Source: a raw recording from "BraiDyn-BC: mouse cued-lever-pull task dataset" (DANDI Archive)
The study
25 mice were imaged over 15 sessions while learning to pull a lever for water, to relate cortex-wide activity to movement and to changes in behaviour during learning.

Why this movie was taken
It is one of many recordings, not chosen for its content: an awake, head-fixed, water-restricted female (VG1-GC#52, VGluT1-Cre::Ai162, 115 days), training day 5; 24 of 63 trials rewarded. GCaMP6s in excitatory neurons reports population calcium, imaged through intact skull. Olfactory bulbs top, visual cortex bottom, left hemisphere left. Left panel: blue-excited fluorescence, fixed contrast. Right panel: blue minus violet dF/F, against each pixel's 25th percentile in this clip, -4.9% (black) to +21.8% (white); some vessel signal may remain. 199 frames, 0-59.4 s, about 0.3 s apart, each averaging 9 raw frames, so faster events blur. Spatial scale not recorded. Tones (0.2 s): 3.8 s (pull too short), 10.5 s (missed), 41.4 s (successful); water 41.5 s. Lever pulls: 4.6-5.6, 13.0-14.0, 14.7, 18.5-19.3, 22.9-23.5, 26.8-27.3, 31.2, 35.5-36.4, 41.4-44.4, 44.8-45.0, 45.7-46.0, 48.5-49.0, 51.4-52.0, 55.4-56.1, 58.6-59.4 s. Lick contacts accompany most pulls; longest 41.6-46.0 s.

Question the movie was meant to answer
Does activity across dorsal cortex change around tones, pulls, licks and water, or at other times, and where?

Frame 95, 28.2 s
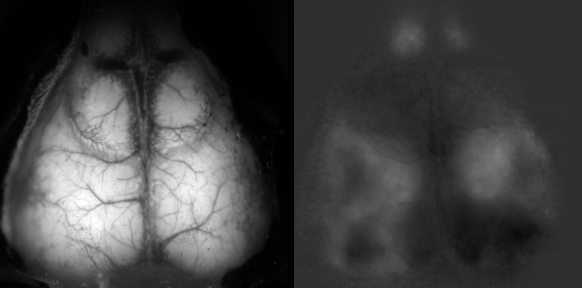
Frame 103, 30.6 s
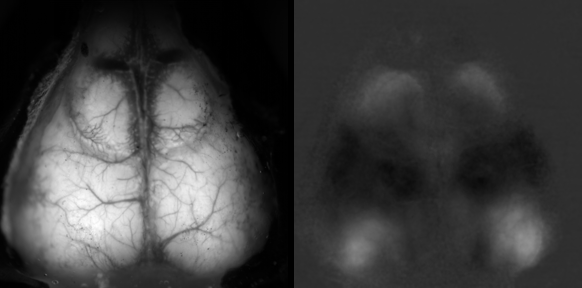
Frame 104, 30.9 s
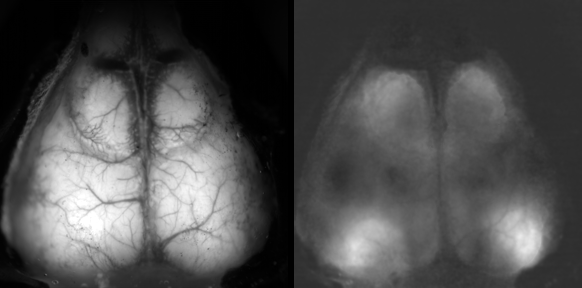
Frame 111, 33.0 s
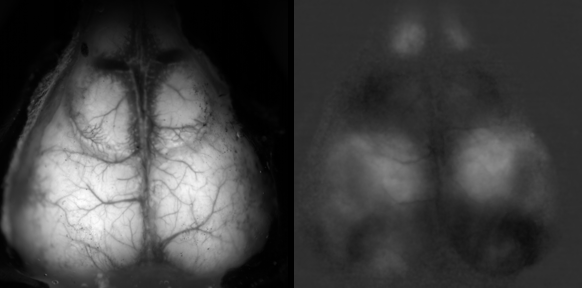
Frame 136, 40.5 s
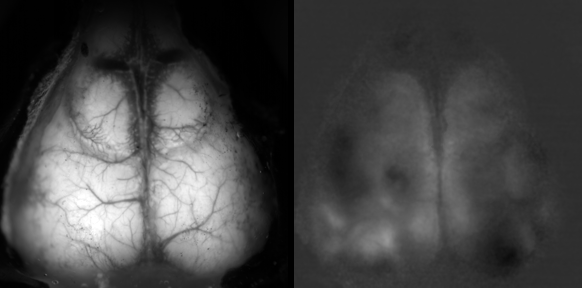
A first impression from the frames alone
Somatosensory cortex falls silent while visual and anterolateral frontal cortex switch on, just before pulls. Seen: at 30.6 s both visual fields and weakly both anterolateral frontal fields are active while the somatosensory band between them is below baseline. At 35.4 s the anterolateral frontal fields are strong, visual cortex moderate and somatosensory cortex still low. At 18.0 s paired medial troughs sit inside otherwise active cortex. At 21.9 s visual patches stay active in a wide trough. The same somatosensory fields become the strongest region within about 1-1.5 s (32.1 s). Known: an inhibitory phase has been described before self-initiated lever pulls (PMC9671502). Inference: an area-specific pause, by inhibition or thalamic gating, may precede movement, or may reflect a state cycle that permits pulling. Neighbouring areas change in opposite directions, which argues against a single global blood signal. The pattern weakens after the reward, which is unexplained.

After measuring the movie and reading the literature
Limb cortex is quiet before many lever pulls
In this mouse the limb-touch area of cortex was at a low ebb before 9 of 12 lever pulls, and in 5 of those 12 visual or frontal cortex was already active, but this is no more than expected from activity of the last pull or lick fading away, and no special silencing signal was shown.

The claim that limb cortex is actively silenced before pulls fails the test it most needs. Compared with moments equally late after the last pull or lick, pre-pull limb activity is not significantly lower in any of four movies (-0.14, +1.2, -2.64 and -0.11%). Small samples leave room for a modest effect, most of all on day 7. Tests against movement onset, pupil and raw violet frames could not be run.

What is seen is still clear. At 30.6 s both visual fields rise while limb cortex is low; at 35.1-35.4 s visual and then anterolateral frontal cortex stand at 10-13% with limb cortex near zero. Limb cortex was in its lowest third before 9 of 12 pulls here and 32 of 46 over four movies of two mice. The full split, with visual or frontal cortex high, came before 5 of 12 pulls here and 17 of 46 overall; it beats random shifts in two of four movies and not in this one. Averaged over pulls, visual and frontal activity just before the lever moved was at chance level here, and 5 of 11 splits were not soon followed by a pull.

The mean limb signal falls slowly from 8.9 to 0.3% with no last-second dip. I therefore read the trough as fading of the previous bout, with the next bout sometimes starting in frontal or visual cortex. That order fits this movie with exceptions but not day 7 for visual cortex, nor mouse #127 for frontal cortex, so I do not extend it. Whether early movement or arousal drives those areas is inferred from the paper's remark that paws and nose move before lever onset.

Processing shapes the picture. In blue light alone, limb cortex is above its baseline at 30.6 and 35.4 s; the negative sign comes from subtracting a raised violet signal. A real sub-baseline trough exists at 29.4-29.7 s. The contrast survives other weights and ROI shifts. Averaging nine frames blurs timing. More than half of the post-reward weakening sits in the violet term, alongside shorter gaps, though frontal peaks also shrink.

The nearest paper I opened, PMC9671502, already reports a negative phase before self-initiated pulls with limb cortex most informative. PMC8285666 shows cue-evoked orofacial suppression beside active frontal cortex. The source plots lever-aligned traces, but no passage I read describes the split. What is left as new is the split itself, in a minority of pulls, without a shown mechanism.

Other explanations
Percentages are judgements; several can coexist.
1. Violet subtraction/blood-volume recovery: deepens the trough, sole cause about 10%. For: implied SS violet climbs -2.1 to +1.6% over the 2 s before pulls while blue SS is flat, 0.5-0.7%, from -1.5 to -0.9 s; the sub-baseline sign at 30.6 and 35.4 s depends on it. Against: blue SS is low before pulls in 4 of 4 movies (low tail <0.05) and the contrast survives every weight.
2. Active area-specific pause by inhibition or thalamic gating: about 5%. For: real blue trough at 29.4-29.7 s while left V is active (right V is -2.9 to -3.5); day-7 residual. Against: 0 of 4 movies show a significant matched deficit; no sharp dip; splits without pulls. Inhibition cannot be seen here: only excitatory cells are labelled.
3. State cycle permitting pulls: about 10%. For: low SS before 32 of 46 pulls; published phase relation. Against: a rhythmic puller gives this automatically; 5 of 11 splits had no pull soon after.
4. Single global blood signal, drift or clipping: excluded as sole cause; neighbours have opposite signs, clipped pixels 0.02% white and 0.23% black.
Weakening after reward: pre-pull corrected SS -2.27 (8 pulls to 41.4 s) to 6.29 (4 later), p 0.006; blue only -0.72 to 2.52, p 0.04; SS violet at later pulls -2.6 to -4.9; gaps since last pull shorter, 2.7 vs 4.4 s, p 0.025. More than half the shift is in the violet term. Against a pure correction effect: pre-pull AL peaks fall 7.9 to 2.6, p 0.012; V does not change, p 0.93; SS vs gap correlation is not significant (-0.43, p 0.18).

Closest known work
Nearest: PMC9671502 (opened in passages): self-initiated lever pulls in mice, widefield calcium; a negative phase from about 5 s before rewarded pulls in lockout trials, limb somatosensory cortex the most informative area, pulls at a narrow phase of slow oscillation. Same: low limb/motor signal before pulls. Differs: averages of rewarded pulls, longer time scale; no passage read reports visual and anterolateral frontal cortex active while limb cortex is low. That split, in 17 of 46 pulls, is all that is left as new, and it beats chance in only 2 of 4 movies.
PMC8285666 (opened in passages): whisker-cued delayed licking; transient reduction in orofacial sensorimotor cortex while secondary motor areas including ALM are excited. Differs: cue-evoked, orofacial, confirmed with spikes and optogenetics.
PMC12871110 (opened in passages): cortical motifs in the second before spontaneous forepaw movement in Shank3 mice; associative motifs about 1 s before, a motor one about 0.6 s before in wild type. Same: areas recruited at different times before movement. Differs: no limb-cortex trough in the passages read.
PMC12307678 (source, opened in passages): lever-aligned area traces.

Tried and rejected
Final-second dip: not seen in the mean. SS deficit beyond time since last pull or lick: not significant in 4 movies. V or AL raised on average before pulls: not in the main movie; on day 7 V (p_low 0.005) and on day 10 AL (p_low 0.03) are below their shift means. General order of areas: not general. Clipping and one global signal: rejected as sole cause. Violet weights: contrast survives, sub-baseline sign at 30.6 and 35.4 s does not. Frame-count enrichment in 1.2 s before pulls: p 0.10 here, 0.22 day 10, 0.015 day 7, 0.005 #127; blue alone 0.29, 0.13, 0.05, 0.035. Frame-wise Fisher tests are set aside because frames are autocorrelated.
Processing: 9-frame averaging (0.3 s) blurs order and cannot resolve lags under a frame; the 25th-percentile baseline makes a quarter of frames 'below baseline' by definition; 1:1 subtraction deepens troughs; a 60 s excerpt limits counts. These cannot by themselves make neighbouring areas differ by over 10% at 35.1 s. 
Not runnable: video-defined movement onset, pupil, raw violet frames, whole sessions. Thresholds were chosen after seeing traces; tests are uncorrected for multiplicity.

